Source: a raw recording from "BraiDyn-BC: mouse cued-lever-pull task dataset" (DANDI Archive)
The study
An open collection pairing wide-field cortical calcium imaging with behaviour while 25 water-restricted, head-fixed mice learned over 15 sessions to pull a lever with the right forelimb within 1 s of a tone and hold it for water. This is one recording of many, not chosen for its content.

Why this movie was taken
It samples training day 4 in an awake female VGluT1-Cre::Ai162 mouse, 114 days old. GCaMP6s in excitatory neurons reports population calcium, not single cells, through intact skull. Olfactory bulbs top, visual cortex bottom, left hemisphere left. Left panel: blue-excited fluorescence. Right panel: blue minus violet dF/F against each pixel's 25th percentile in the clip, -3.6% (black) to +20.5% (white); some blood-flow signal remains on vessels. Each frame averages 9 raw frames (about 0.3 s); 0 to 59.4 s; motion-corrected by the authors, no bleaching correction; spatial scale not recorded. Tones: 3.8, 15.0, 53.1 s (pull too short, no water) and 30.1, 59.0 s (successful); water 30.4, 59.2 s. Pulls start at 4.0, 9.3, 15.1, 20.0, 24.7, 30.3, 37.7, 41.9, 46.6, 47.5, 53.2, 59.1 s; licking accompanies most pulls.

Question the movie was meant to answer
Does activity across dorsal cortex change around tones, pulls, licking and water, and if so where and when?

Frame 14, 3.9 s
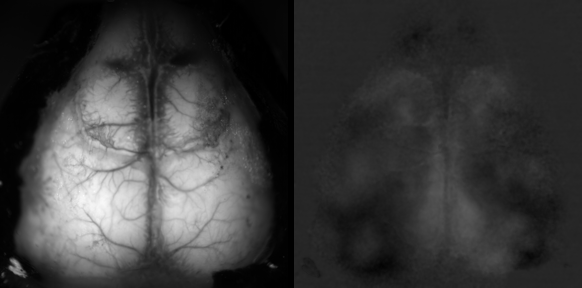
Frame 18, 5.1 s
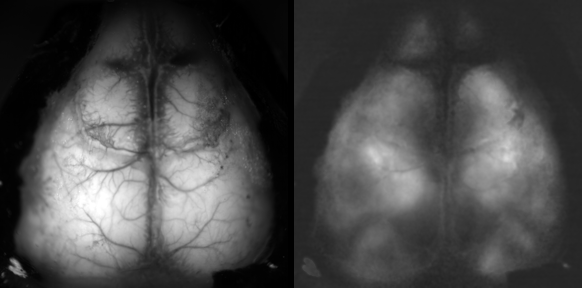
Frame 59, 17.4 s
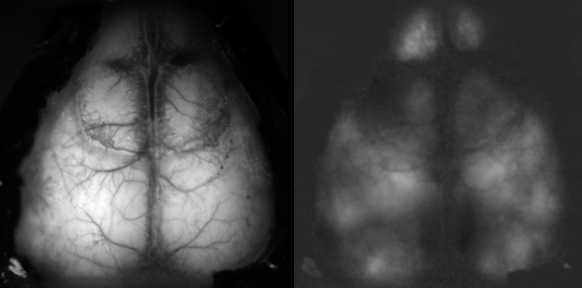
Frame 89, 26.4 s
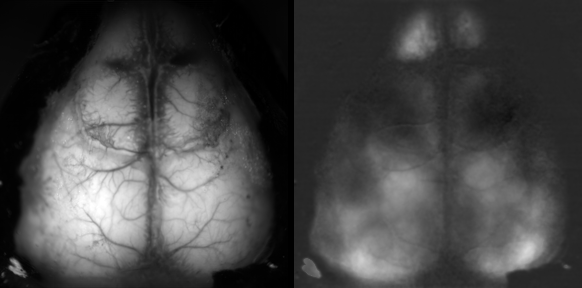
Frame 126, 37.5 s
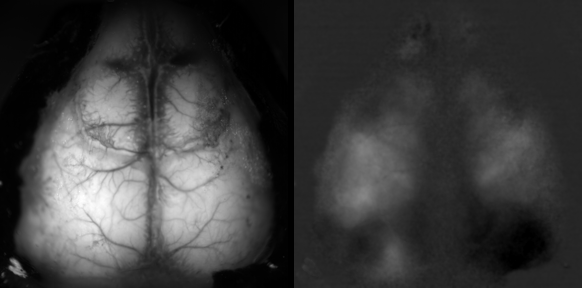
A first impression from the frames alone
Two different pre-pull cortical states lead into the same sensorimotor response. The frames show at least two maps before pulls. Paired retrosplenial strips, with lateral cortex low, precede some pulls (3.9 s, around 20.0 s, and most sharply 46.2 s). Paired anterolateral frontal foci, with most other cortex low, precede others (8.4, 23.7, 28.8, 52.5 s). Some pulls mix the two or lack both: persistent lateral somatosensory activity precedes 37.7 s and a visual surge precedes 15.1 s. All lead into a similar bilateral frontal-limb response. The notes treat each pattern alone as possible preparation. Inference: the mouse may reach the pull by separate routes, for example lick-led (anterolateral frontal cortex is linked to licking in other work) versus arousal- or posture-led. Neither state would then be a necessary preparatory signal.

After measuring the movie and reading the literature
Varied brain maps precede one pull response
In one mouse, activity over the cortex just before a lever pull varied from pull to pull about as much as it does between pulls, then became more alike once the pull began, and we found no evidence for two separate routes into the pull.

First, what is missing. Whether either pre-pull map reflects licking, posture or arousal needs face, paw and pupil video, which was not available. Pull-locked behaviour was tested in one mouse only. The test of the reader's central idea that could be run, excess over matched windows without a pull, came out against it: neither map exceeded windows more than 2.4 s after the previous pull (retrosplenial p=0.90, frontal p=0.51).

The maps themselves are seen. Retrosplenial strips flank the sagittal sinus, match across hemispheres and are present in uncorrected blue fluorescence; so are the paired anterolateral frontal foci (16). In this clip, of 11 pulls, 2 followed the retrosplenial map only, 5 the frontal map only, 4 neither and none both. Over three sessions of this mouse the counts are 13, 6, 13 and 1 of 33 (34). Two of the three cited retrosplenial examples, at 3.9 s and about 20.0 s, fall in frames that include the pull onset, and the signal just before was near baseline (33). The 0.3 s averaging produced that.

Maps before different pulls were unrelated (median r 0.02) and became alike after onset (0.76), and the same direction held in both other sessions (21), also with equal averaging (34). But the spread before pulls is close to the spread between pulls, and on day 2 the spread after onset is not below it (34). The source paper already reports that variability falls after pull onset, and ascribes it to stereotyped movement (31). That is the nearest known result; only the tally of two maps is left as new.

The two routes are not supported. The balance of the maps did not predict hold time or a tone-led start (21). In this clip licking never led the pull, and body load beforehand was low in 10 of 11 pulls (33). The excess of the frontal map in this clip disappears once time since the last pull is allowed for (p=0.84; 34). Both templates also matched frames without pulls in three other mice, loosely in one (26).

Some results go the other way. Retrosplenial activity relative to the whole cortex exceeded all control windows in pooled data (p=0.001; 16), and weakly after adjustment for time (p=0.04; 34). Both maps passed a jitter test, retrosplenial pooled and frontal in this clip (21), though templates came from pre-pull frames. The maps rarely coincided before pulls. A single cluster was preferred to two (21), but simulation shows 33 pulls would often miss two overlapping classes (34), so two classes are not excluded.

My reading, about 75% likely, is that in this mouse pulls start from the ordinary varied maps of the interval, with perhaps a small retrosplenial rise near onset, and that the movement then imposes a common response. Its cause is inferred. That 13 of 33 pulls followed neither map fits the reader's last point, that neither is necessary. Distributed pre-pull prediction (15) and retrosplenial and motor motifs before forepaw movement (25) are already described.

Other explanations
1. Two discrete routes, lick-led and arousal/posture-led (about 8%). For: orthogonal templates; only 1 of 33 pulls had both. Against: 13 of 33 had neither; no lick lead (this clip); no excess over late-ITI windows; one Gaussian preferred (BIC 69.3 against 76.3; 21). That last test is weak: simulated two-class data at n=33 were detected in 87, 34 and 10% of runs at within-class SD 0.15, 0.20 and 0.25 (34), so bimodality is not excluded.
2. Phases of one sequence, ALM then RSP (about 12%). For: before 9.3 s, ALM in frames 29-30 then clearer RSP in frame 31 (2). Against: 46.6 s shows RSP without strong earlier ALM (17).
3. Blood-flow or motion artefact as source of the maps (under 5%). Bright vessels at onset (frame 68; 2) are residual signal, but the strips flank the sinus (16). Violet alone unavailable.
4. Time since the last pull explains any excess. It removes the ALM excess here and most of the RSP excess (34); this is part of the best explanation.

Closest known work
Nearest: PMC12307678 (opened, passages), same dataset, variability falls after pull onset. What is left as new: only the per-pull tally of two named maps in one mouse.
PMC9671502 (opened, passages): self-initiated lever pulls are predictable seconds ahead from distributed cortex including retrosplenial; PCA of pre-pull body movements showed no obvious clusters. It decodes rather than sorts maps.
PMC12871110 (opened, passages): parietal-retrosplenial and motor motifs in the second before spontaneous forepaw movement; Shank3 mice and littermates.
PMC10255067 (opened, passages): ALM units around spontaneous licks and forelimb pulls, so ALM is not lick-exclusive.
PMC13313688 (opened, passages): retrosplenial first to discriminate context in a whisker-lick task.
PMC13738511 / PMC13746218 (opened, only abstract available): phase of a spontaneous rotational mode at cue time predicts lever pulling; continuous phase, not two classes.
Gilad et al. 2018: reference 8 of the source paper, not found by search (28), not opened.

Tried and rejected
Could not be run: pupil, paw and face video; violet channel; all trials of 15 sessions; pull-locked test in a second mouse.
Came out against the finding: excess over late-ITI windows (none; 34); ALM excess after time adjustment (none; 34); prediction of hold or cue/self (none; 21); lick lead (none in this clip; 33).
Came out against my own reading: RSP pooled excess (p=0.001; adjusted p=0.04); jitter tests for RSP pooled and ALM in this clip (p=0.0005 each); both maps together in only 1 of 33 pulls, so my first statement that they commonly mix was too strong; the mixture test is underpowered (34); on day 2 the SD after onset is not below ITI controls (34).
Also: pre-map against response-map similarity rho -0.12, 0.29, 0.14, untested for significance (21); RSP covaries with visual cortex across pulls (rho 0.68; 16).
Processing: both templates were taken from pre-pull frames, which favours pre-pull matches. The 0.3 s averaging blurs order and put onset into two cited frames. Post-maps average four frames and pre-maps two; with two frames the correlations after onset remain 0.78, 0.64 and 0.52 (34). The 25th-percentile baseline sets what counts as dark or bright. The 59 s excerpt is one minute of a 30 min session, so rates are not session rates.

